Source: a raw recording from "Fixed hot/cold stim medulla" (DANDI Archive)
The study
Live larval zebrafish are imaged by two-photon microscopy while the water flowing past them is warmed and cooled, to ask how neurons of the medulla represent hot and cold. Optical planes through the hindbrain were recorded one after another, each during its own run of the same temperature sequence.

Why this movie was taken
It is one plane (index 6) of that series, from fish 73, 6 days post fertilisation, nac -/-; Elavl3-H2B:GCaMP6s. It was not chosen for what it shows and may be uneventful. The indicator is in neuronal nuclei: each small spot is a nucleus, brighter when its neuron is active. One grey panel, 0-1068 s, 171 frames, each a 6.3 s average (15 raw frames), so faster changes are blurred. Pixels are 0.893 µm. Approximate water temperature: 25 °C at start; cools to 20.5 (36-85 s); warms in steps to 32 (85-226 s); cools from 311 s, reaching 19 by 503 s; warms to 24.4 (503-554 s) and 30.7 (632-670 s); cools from 741 s, reaching 19 by 974 s; warms to 27 (974-1015 s); dips to 25.8, then 27.5 at the end. Smoothed, fixed contrast, no motion or bleaching correction; the plane can drift, the field can include neighbouring regions, and the view may be rotated or mirrored.

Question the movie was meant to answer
Does nuclear fluorescence in this plane change with water temperature, and if so, in which cells, when and in which direction?

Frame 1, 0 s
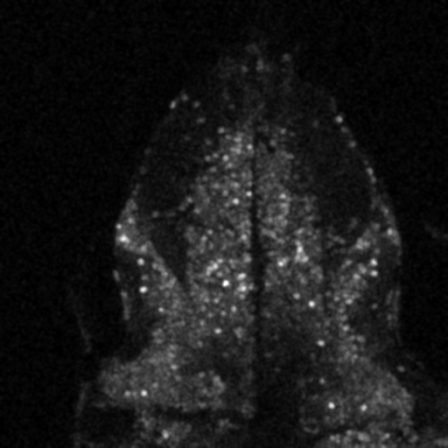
The system is the hindbrain of a 6-day-old zebrafish larva, where neurons of the medulla receive temperature information and help shape swimming. In other work, trigeminal sensory neurons innervating the head skin carry thermal signals into the hindbrain, where cells become excited or suppressed by warming, some tracking the level and others the rate of change. A fish cannot regulate its body temperature internally, so this circuit probably helps it steer toward tolerable water. The experiment asks which medullary neurons follow cooling, warming or both.

Spiking admits calcium, which brightens GCaMP6s in the nucleus; nuclear signals rise and decay over seconds, so they report slow activity best.

Two columns of packed neuronal nuclei flank the dark midline. The dark flanks have few nuclei and are probably neuropil, where axons and dendrites meet. The tapering end is probably caudal, and the broad lobes at the other end probably belong to the cerebellum, with perhaps tectum beyond.

At 25 °C, before the first cooling, most nuclei are dim, while scattered ones and loose clusters on both sides of the midline are bright. These may be tonically active or simply express more indicator; one frame cannot separate the two, so this serves as the baseline.

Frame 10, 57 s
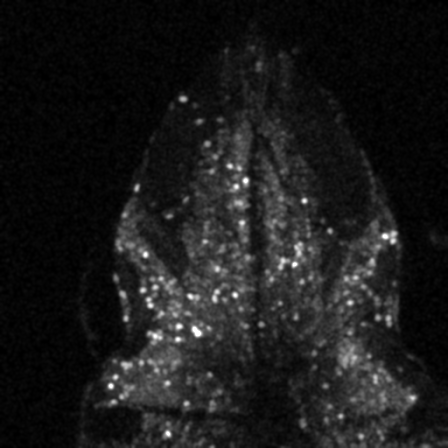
Cooling seems to recruit a distributed subset of hindbrain neurons. As the water starts cooling at 36 s, nuclei in the lateral hindbrain, toward the cerebellum and beside the midline brighten by 38 s, strengthen by 50 s and stay bright at 57 s, while most neighbours remain dim. Direct cooling of the indicator should affect all cells alike, so this selectivity points to calcium entering particular neurons, probably driven by cold-sensitive input. The slow climb fits nuclear calcium building up as they fire, but arousal or swimming could contribute, and one cooling cannot separate level from rate.

Both sides take part, more strongly on one, perhaps because the plane is tilted. A strip of nuclei outside the brain, possibly a cranial ganglion, also brightens. One rostral cluster was already rising by 25 s, so cold did not start its activity.

The tissue shifted between 0 and 13 s, exposing different cells, so 13–25 s is the better baseline.

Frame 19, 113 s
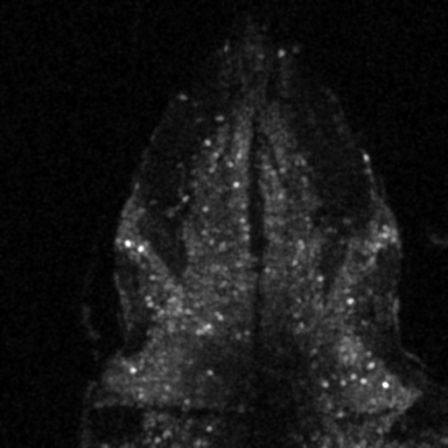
Cold-recruited neurons fall quiet as warming begins. Nuclei in the lateral hindbrain, beside the midline and in the strip outside the brain brighten further to 75 s, late in the cooling. Many have dimmed by 88 s, just after the water turns at 85 s, and most are near background by 113 s, with the water only back to about 24 °C. At about 22 °C, the population carries less than half as much signal while warming (94 s) as it did while cooling (69 s), so these cells do not simply report cold level. They probably lose drive when temperature starts to rise, although adaptation or waning arousal could contribute. Slow indicator decay blurs when firing stopped.

A smaller set takes over: of a pair of nuclei at the lateral hindbrain edge, one is bright by 88–94 s and the other lights at 101 s, and both are still bright at 113 s. Scattered cerebellar nuclei flare at about 101 s, then partly fade. The water is still near 23 °C then, so these cells may signal the onset of warming, hold a slow cold signal, or follow a swim bout. Tissue borders stay largely in place, so drift alone is unlikely to explain this exchange, though a small focal shift could alter individual nuclei.

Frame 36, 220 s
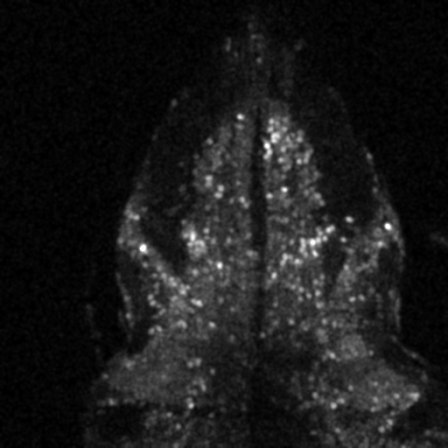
Heat now recruits a large medullary population. Through most of the warming, few neurons follow the water: a nucleus at the neuropil edge switches on by 132 s and is still bright at 201 s, as a warmth-level cell might. A nucleus beside the caudal midline is dim at 113–145 s, lights by 163–170 s as the water reaches 28–29 °C, is joined by a neighbour at 182 s, and stays bright to 220 s while nearby nuclei keep their places, making it a better heat candidate. From 207 s, soon after the last warming step begins, near 30 °C, dense groups brighten in the caudal medulla, mostly on one side, and in lateral clusters on both sides; they are strong by 220 s, near the 32 °C peak.

Warming began at 85 s, so the large population is not simply signalling that temperature is rising. A hot threshold, probably feeding escape circuits, fits better, although a vigorous swim or struggle could also explain the sudden, lopsided recruitment.

The neuropil-edge nucleus fades between 201 and 214 s and the caudal tissue looks different, so the plane probably shifted, perhaps with movement. New cells may have entered focus, but such intense, clustered brightening suggests real activity as well.

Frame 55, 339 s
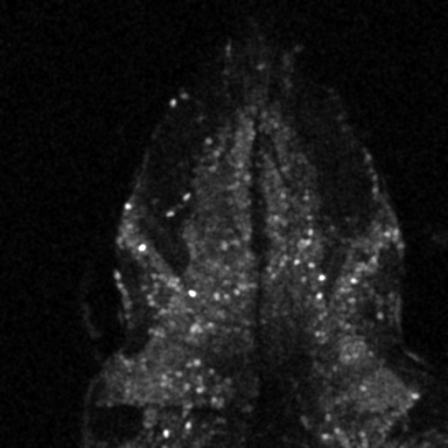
The large heat-recruited population fires in two pulses and then quiets while the water is still hot. The caudal group and lateral clusters dip at 226 s, return more strongly at 232 s, fall sharply by 239 s and are mostly dim by 258 s, although the water stays above 31 °C until 311 s. This weakens my hot-threshold reading: these cells do not hold a steady heat signal. They adapt, or they fired with struggles as the peak arrived. The heat-candidate nucleus beside the caudal midline outlasts them, bright to about 258 s, then fades in steady heat too.

Further bursts recruit other cells: weaker ones at 264 and 276 s favour the opposite column, and a broad one at 283 s involves both while the tissue blurs and edge spots change, probably with movement. Another, mainly in that opposite column, flashes at 327 s, just after cooling begins and near 30 °C, so these are more likely behavioural episodes than temperature signals.

A few lateral hindbrain nuclei stay bright from 302 to 339 s, as do two at the neuropil edge. All were on before cooling began, so cold did not start them.

Twenty-eight seconds into cooling, one medial hindbrain nucleus has newly lit, but no broad cold response appears. The fall is about as fast as the first, so falling temperature alone seems insufficient; cold cells may need cooler water. The cleft beside the caudal midline has reopened, so some may be out of view.

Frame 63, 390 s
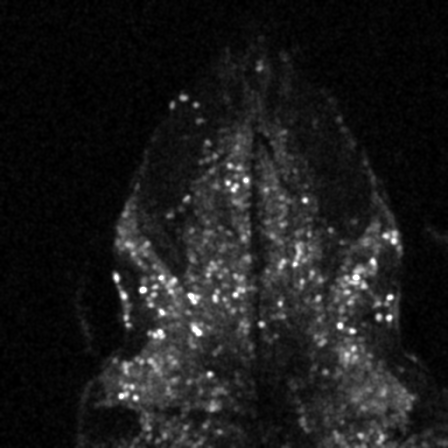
Cooling again recruits a distributed hindbrain population, by 390 s nearly as strongly as late in the first cooling. Nuclei in the lateral hindbrain on both sides, beside the midline and in the strip outside the brain begin brightening around 358–364 s, as the water passes 26–27 °C, and climb through 390 s. These are the regions that answered the first cooling, so repetition makes a cold-driven input more likely than chance arousal. The strip's early rise would suit a sensory ganglion, though its identity is a guess. A caudal cluster beside the midline, mainly on one side, joins from about 371 s.

The first 4 °C of this fall drew little gradual response, and the clear rise came as the water cooled to near 23.5 °C, at a rate much like the first cooling. That supports my suggestion that these cells need cool water, not just falling temperature; the change from recent warmth could still add to the drive.

Meanwhile, two lateral nuclei that were bright in hot water fade after 358 s, and the neuropil-edge pair dims, as warmth-level cells should. A small focal shift could contribute to single-cell losses, but hardly to the gradual, bilateral gain.

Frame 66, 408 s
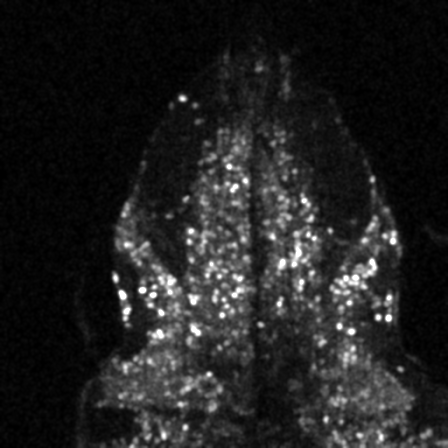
A broad medullary population joins the cold-recruited cells almost at once. From 390 to 402 s the gain is gradual, strongest in the lateral hindbrain and the medial column on one side. By 408 s, many nuclei in both columns, from the caudal medulla toward the cerebellum, brighten within a single 6 s step. The water is near 21.5 °C and still falling fast, so cold drive is strong, but a smooth fall would hardly produce such a jump by itself. A swim or struggle, perhaps provoked by accumulating cold drive, fits better.

The caudal cleft stays open and the edge landmarks hold, so refocusing is unlikely to explain the gain; these nuclei probably did fire. The newly recruited cells are mostly not those of the heat pulses: both columns take part about equally, without the lopsided caudal group seen at 220 s. Different episodes thus engage different medullary sets, which would suit different movements, though none was recorded.

The strip outside the brain stays bright and strengthens, consistent with continuing sensory input, while a few cerebellar nuclei had already been fading before the jump.

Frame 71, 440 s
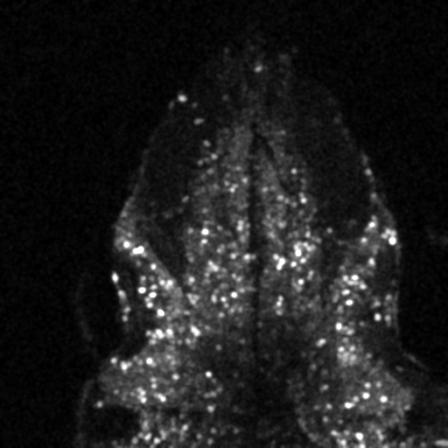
The broad medullary recruitment subsides as the fast cooling gives way, from about 419 s, to a slow drift near 20 °C, so that population is not holding a cold-level signal. After 415 s, nuclei in both medial columns dim step by step. The caudal medulla loses most, whereas a compact medial cluster on one side and much of the lateral hindbrain stay bright at 440 s. A brief burst followed by slow nuclear calcium clearance would fit, on top of a more persistent cold response. The caudal cleft stays open throughout, so refocusing is unlikely to explain the loss.

Scattered cerebellar nuclei on both sides brighten from about 421–427 s, clearest by 433–440 s. They may be cells recruited by colder water or by the movement's aftermath.

The strip outside the brain peaks at about 415 s, then loses roughly a third of its brightness by 440 s although the water is as cold as before. This weakens my reading of steady sensory input and suggests that its drive depends on how fast temperature is falling, or adapts; drift is possible but less likely.

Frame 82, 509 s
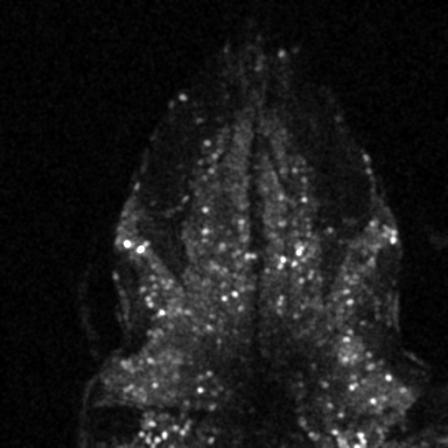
Cold-recruited neurons split into two groups while the water drifts slowly from 20 to 19 °C. One group, including much of the strip outside the brain and many lateral and medial nuclei, dims steadily from 440 s and is faint by 496 s, before warming starts at 503 s. It adapts, or it needed the fast fall that ended near 419 s. A second group holds nearly level from about 430 to 496 s: part of the compact medial cluster on one side, nuclei in both columns, the lateral-edge pair and many cells near and beyond the cerebellum. These cells could carry sustained cold. Landmarks and the caudal cleft stay largely in place, so drift alone is an unlikely cause of either course.

A broad burst interrupts this at 471 s, lighting nuclei along the outer edges of both columns and at the caudal tip, then fading within about 12 s. It comes in steady cold, so a swim or struggle fits better than a thermal signal.

One cerebellar nucleus newly lights by 496 s, too early to be a warming response. My first-cooling reading needs tempering: adaptation may have contributed to that decline in some cells. Six seconds of warming is too short to judge its effect.

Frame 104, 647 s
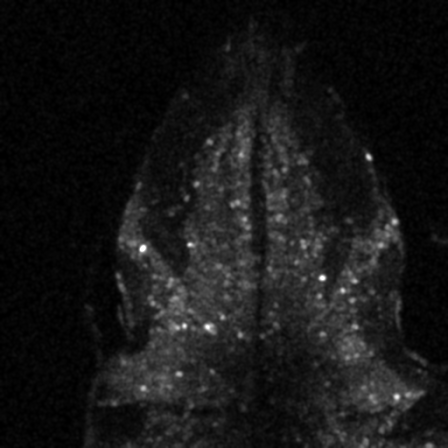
Warming silences most of the remaining cold-associated neurons and leaves a sparse set active. A brief burst at 515–521 s first lights nuclei at the caudal tip, along the columns and in the cerebellum on one side, much like the burst at 471 s, so movement or arousal probably overlaps the start of warming. By 534 s, near 22 °C, the compact medial cluster, many cerebellar nuclei and the groups beyond the cerebellum have dimmed. Two lateral-edge nuclei outlast them and are lost by 553 s. Cells that had held through a minute of steady cold thus fall within about 30 s of the reversal, while the water is still cool, so rising temperature probably removes their drive, although the caudal cleft narrows as the plane shifts.

The neuropil-edge pair strengthens during warming, is bright by 553 s and persists at 24.4 °C. Yet both fade between 616 and 635 s, before or just as the second warming begins, which weakens the warmth-level reading unless they left focus. A nucleus near the cerebellar border builds from 534 to 603 s and flickers afterwards, making it another warm-associated candidate.

Small medial groups and one lateral-edge nucleus brighten by 622 s, before the second warming begins, so spontaneous activity or arousal is likelier. Fifteen seconds into that warming, no broad heat response appears.

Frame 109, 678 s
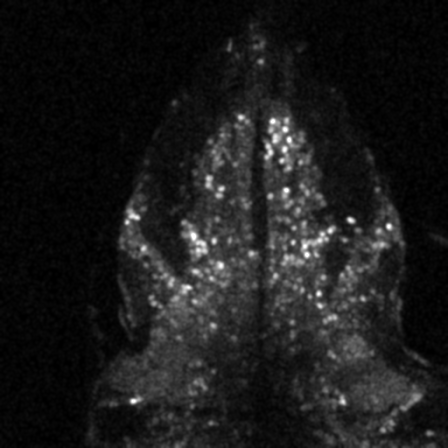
Warm water again recruits a large medullary population, in two pulses. The nucleus beside the caudal midline that lit near 28 °C in the first warming is dim through 647 s and lights again by 653 s, at about the same temperature, which makes it the most repeatable heat-associated cell so far. Nuclei in the caudal medulla, denser on one side, and in lateral clusters on both sides then brighten abruptly at 660 s, near 29 °C. They largely dim by 672 s, then return more strongly at 678 s, after warming ended. The arrangement closely matches the two pulses at 220 and 232 s, so heat probably makes this pattern more likely. A smooth temperature rise should not pulse, however; heat-provoked struggles fit better.

A bright spot at the tissue edge fades in both pulses and returns between them, while nuclei near the caudal tip appear, so the brain probably moves reversibly. Focus therefore exaggerates the pulses, perhaps including their fast decay.

The warm-associated nucleus near the cerebellar border also dims and reappears, so its losses are not clearly neural. One lateral-edge nucleus remains dim at 672 s, when the landmark has returned, suggesting that its activity really fell.

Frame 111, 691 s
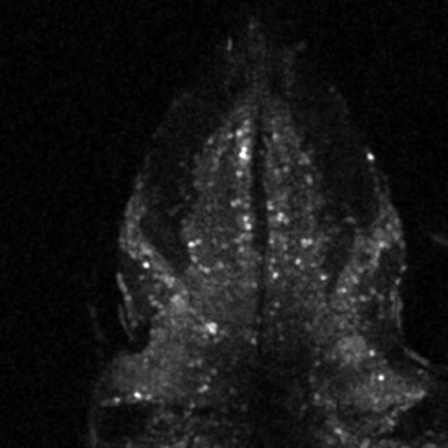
The second heat-associated pulse collapses while the water stays near 30.7 °C, so this population again fails to hold a heat-level signal, as after the first peak. By 685 s the dense caudal group and the lateral clusters have lost most of their nuclear calcium signal. The bright edge spot returns in the same step, so refocusing as the brain settles back probably accounts for much of that sudden drop. The lateral cluster keeps fading to 691 s with the spot in place, which fits slow calcium clearance after firing stops.

A sparser set now stands out. Nuclei lining the midline, most strongly a caudal group on the side less recruited in the pulse, are faintly visible at 685 s and bright by 691 s. They may be released from inhibition, active after a struggle, or simply sharper as the tissue steadies. The warm-associated nucleus near the cerebellar border also strengthens in steady heat, keeping it a candidate, though its link to focus remains a doubt.

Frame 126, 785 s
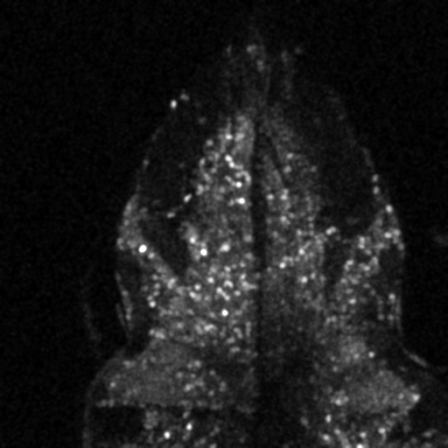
A large hindbrain population fires abruptly early in the third cooling. Between 766 and 785 s, nuclei light up densely from the caudal medulla toward the cerebellum, mainly in one column, with weaker gains opposite and in both lateral hindbrains. The water is near 28 °C, so cold level cannot explain this. The strip outside the brain barely brightens, unlike in earlier coolings, so a struggle or swim seems likelier than sensory cold drive. The set resembles the brief burst at 327 s, also early in a cooling from hot water, so the turn from heat to cooling may provoke this kind of episode. The favoured column is opposite to the one in the recent heat pulses, perhaps reflecting a movement toward the other side, but the reopened caudal cleft and changed edge spots show that the plane has shifted too.

Before this, the midline caudal nuclei fade by 722 s in steady heat, as a decaying aftereffect would, and the heat-candidate nucleus beside the caudal midline fades from about 716 s, also before cooling. Near the cerebellar border, the warm-associated nucleus is joined by neighbours by 722 s; this cluster weakens after cooling begins and is nearly lost by 766 s, strengthening its link to warmth, though slow drift could contribute.

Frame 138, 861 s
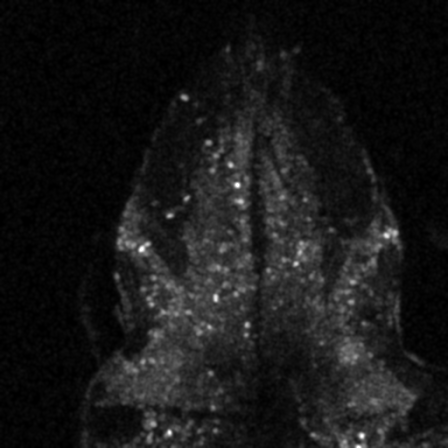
The burst that opened the third cooling dies away, and no broad cold response replaces it. Nuclei of the densely recruited column lose most of their calcium signal by 798 s, then fade slowly through 861 s, as expected after brief firing, perhaps from a struggle. In the strip on one side, a few nuclei light strongly at 792 s and decay by about 829 s, so even these presumed sensory cells can join such an episode near 27.5 °C. A smaller burst in the same column flashes at 842 s. The caudal cleft stays open, so refocusing alone is an unlikely cause of the decline.

Cooling was fast only to about 814 s; since then the water has drifted slowly from 26 to 25 °C. At nearly this temperature in the second cooling, with the water falling about 0.1 °C per second, the cold-recruited cells carried three to four times as much signal. A temperature near 25 °C is therefore not sufficient; these cells probably need a continuing fall, colder water, or both.

A few lateral-edge nuclei on both sides stay bright, while cerebellar nuclei on one side flare together at 836 s and are lost by 861 s, more like transient activity than temperature tracking. The neuropil-edge pair persists and is bright at 848 s despite cooling, further weakening my warmth-level reading.

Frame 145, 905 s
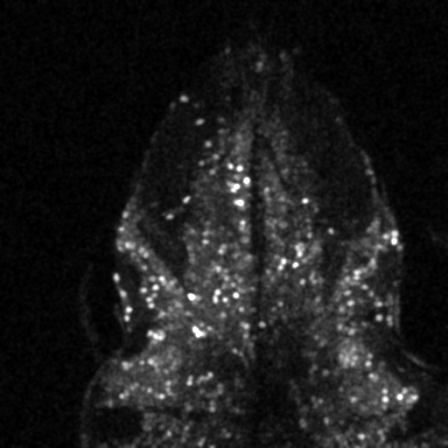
The cold-associated hindbrain population returns when fast cooling resumes. The water had drifted near 25 °C for about a minute; it begins to fall quickly again at 875 s, and nuclei in the lateral hindbrain, nearly unchanged until 873 s, start brightening by 880 s. By 892 s, near 23 °C, they are bright on both sides, along with medial groups, cerebellar nuclei and the strip outside the brain; most persist at 905 s.

The response follows the renewed fall within about 6–12 s. In all three coolings, the clear rise has come with the water between about 26 and 22 °C and falling at roughly 0.1 °C per second, whereas fast falls at higher temperatures, or a slow drift near 25 °C, recruited few of these cells. They may therefore combine cool water with the rate of cooling, though three trials leave this tentative.

One lateral-edge pair fades from 892 s as its neighbours brighten, perhaps through inhibition. The caudal cleft stays open, but spots beyond the cerebellum change, so a focal shift may exaggerate the step from 880 to 892 s.

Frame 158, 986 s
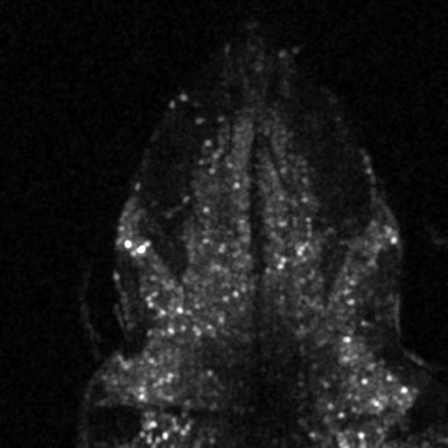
Cold-recruited neurons again divide once the fast fall ends near 925 s, and warming then silences most of them. In the lateral hindbrain, medial columns and strip outside the brain, many nuclei peak around 917–930 s and fade by 961–974 s as the water drifts from 20 to 19 °C. Others, including much of the compact medial cluster and cells near and beyond the cerebellum, hold or rise through 968 s, as they did in the second cooling, so they are better candidates for sustained cold.

Between 974 and 986 s, most of both groups dim sharply; the sustained cells lose about half of their signal. The water is only about 20.5 °C at 986 s, colder than at 905 s, when these cells were brighter, so even the sustained group does not report cold level alone. Loss of drive, or active inhibition by warming, fits better. The caudal cleft stays open, though a second spot at the tissue edge suggests slight drift.

Two lateral-edge nuclei strengthen during cooling and remain bright 12 s into warming, as a pair there did after the second cooling; they could carry sustained cold, or simply clear calcium slowly. Cells beyond the cerebellum, possibly tectal, brighten from 942–961 s, before warming, so the temperature reversal did not start them.

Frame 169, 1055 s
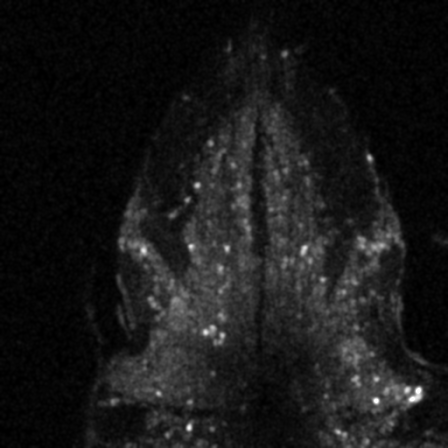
Warming finishes silencing the cold-recruited population, and a small warm-associated group takes over. The strip outside the brain and most lateral and medial hindbrain nuclei are dim by 999–1011 s. The lateral-edge pair outlasts them, still bright at 999 s but largely lost by 1011 s, when the water is near 26 °C. This abrupt loss makes sustained cold drive likelier than the slow clearance I offered, though the narrowing caudal cleft shows a plane shift.

The nucleus beside the caudal midline that lit in both earlier warmings lights again, from about 1011 s with one dip and strongly at 1024–1037 s, then dims by 1043 s as the water cools slightly from 27.4 °C. Near the cerebellar border, a compact cluster lights by 1018 s, strengthens to 1043 s and weakens by 1055 s. It lies where the warm-associated cells were seen after the second warming, strengthening that link; its build-up after warming stops at 1015 s suggests integrated warmth or slow nuclear calcium. A neuropil-edge nucleus also brightens by 1018 s, then fades.

No broad medullary burst like the heat pulses occurs near 27 °C, consistent with that pattern needing stronger heat. A lateral cerebellar group flares at 1055 s on one side only, perhaps spontaneously.

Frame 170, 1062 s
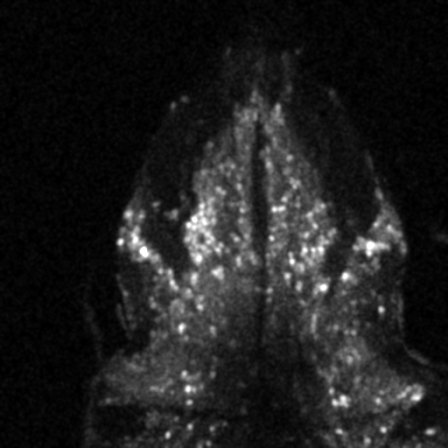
A broad medullary population fires abruptly in mild water, so strong heat is not necessary for such a burst. Within one 6 s step, nuclei light up in both columns, packed densely along the outer edge of one and more scattered in the other, and in the lateral hindbrain on both sides. The water is only near 26–27.5 °C after a small dip, a change that seems too slight to drive so many cells directly. A spontaneous or weakly provoked swim or struggle, engaging premotor and arousal neurons, fits better. The set differs from the heat pulses, which centred on the caudal tip of the other column, and most resembles the blurred burst at 283 s, so it does not tell us whether that heat pattern needs strong heat.

The bright edge spot vanishes and the spots beside the neuropil change, so the plane has shifted, as movement would cause, and refocusing probably accounts for part of the gain and of the likeness to 283 s. The compact warm-associated cluster near the cerebellar border disappears in the same step, so its loss cannot be read as silencing. The lateral cerebellar group dims only partly.

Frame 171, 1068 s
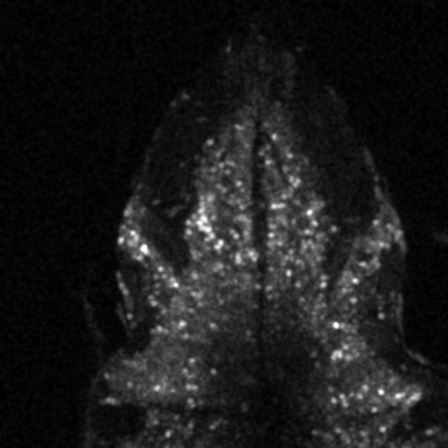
The burst is already collapsing, within about 6 s and with the water still near 27.5 °C, as after the earlier bursts. The dense group along the outer edge of one column shrinks to a short chain of bright nuclei, the caudal medulla dims, and the brightest lateral hindbrain cells on the opposite side are lost. The caudal cleft reopens in the same step, so the tissue is probably settling back after movement; refocusing and slow calcium clearance both contribute.

A few nuclei beside the midline brighten as the burst fades, recalling the midline set after the second heat pulse. The compact warm-associated cluster near the cerebellar border does not return, and the edge landmark is still missing, so focus may be hiding it.

Across the run, repeatable cold recruitment is the best-supported thermal response: it grows as the water falls below about 26 °C, part of it holds through steady cold and part adapts, and warming ends both. Warm-associated cells are few, led by one nucleus beside the caudal midline, while the broad bursts more likely reflect behavioural state, which only a tail recording could confirm.

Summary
Neurons of the larval hindbrain probably receive thermal signals from sensory ganglia in the head, and their spiking loads the nucleus with calcium that GCaMP6s reports. Cooling recruited a distributed, bilateral set three times, about a third of the roughly 520 detectable nuclei: lateral hindbrain cells, medial groups, cerebellar cells and a strip outside the brain brightened at about 38–75 s, 358–415 s and 880–930 s. The rise came mainly once the water was below about 26 °C and falling fast. In the steady cold that followed (430–503 s, 930–974 s), part of the set faded and part held its signal; warming silenced both, mostly within about 30 s. They resemble a mixture of cooling-rate and cold-level signals.

Warming left fewer active cells: one nucleus beside the caudal midline repeated in all three warm periods (163–258, 653–728, 1011–1037 s), with a less regular group near the cerebellar border. Separately, medullary populations fired in abrupt bursts, strongest at 220–232, 283, 408, 471, 660–678, 785 and 1062 s, at very different temperatures. Most collapsed within seconds to tens of seconds, some with tissue shifts. Swims or struggles would explain them, but behaviour was not recorded here.

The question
Yes for cold, tentatively for warmth. Nuclear fluorescence rises during cooling in lateral and medial hindbrain cells and in the strip, and falls on warming, most clearly between 974 and 1011 s. Two other planes of this fish show the same time course, and two other fish show it too, weakly in one. At about 22 °C the set is far brighter while cooling than while warming, and near 25 °C brighter in a fast fall than in a slow drift, so it does not report level alone. Warm responses are weak: the caudal nucleus lights near 28 °C in two warmings and near 26–27 °C in the third, but fades in steady heat. Drift, only three unequal coolings and unrecorded movement prevent a firm split between level, rate and arousal.

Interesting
1. Cold cells split into adapting and sustained groups, and a cell's course in the second cooling predicted its course in the third. In two other planes of this fish the relation recurred, weakly in one. They may carry change and level separately. Confidence is moderate, because focus could favour some cells. Test with long holds at several cold temperatures.

2. Bursts came in distinct patterns. The four heat pulses (220, 232, 660, 678 s) recruited the same lopsided caudal set, while 327 and 785 s, both early in cooling from hot water, favoured the other column. They may reflect different movements or turn directions; in other work, a hindbrain population biases swim direction [PMC4841782]. Confidence is low to moderate, because a shifting plane could imitate sidedness. Record the tail during volumetric imaging, then repeat under paralysis with motor-nerve recording.

3. The tissue slides by about 4 µm in step with temperature, reversibly, in three planes of this fish. Thermal expansion or muscle tone could cause this, and any accompanying focus change could create some "thermal cells". Another fish shows cold cells without such sliding, so it does not explain the main response. I am fairly sure of the movement, but unsure of its cause. Image a calcium-insensitive nuclear marker alongside GCaMP6s.

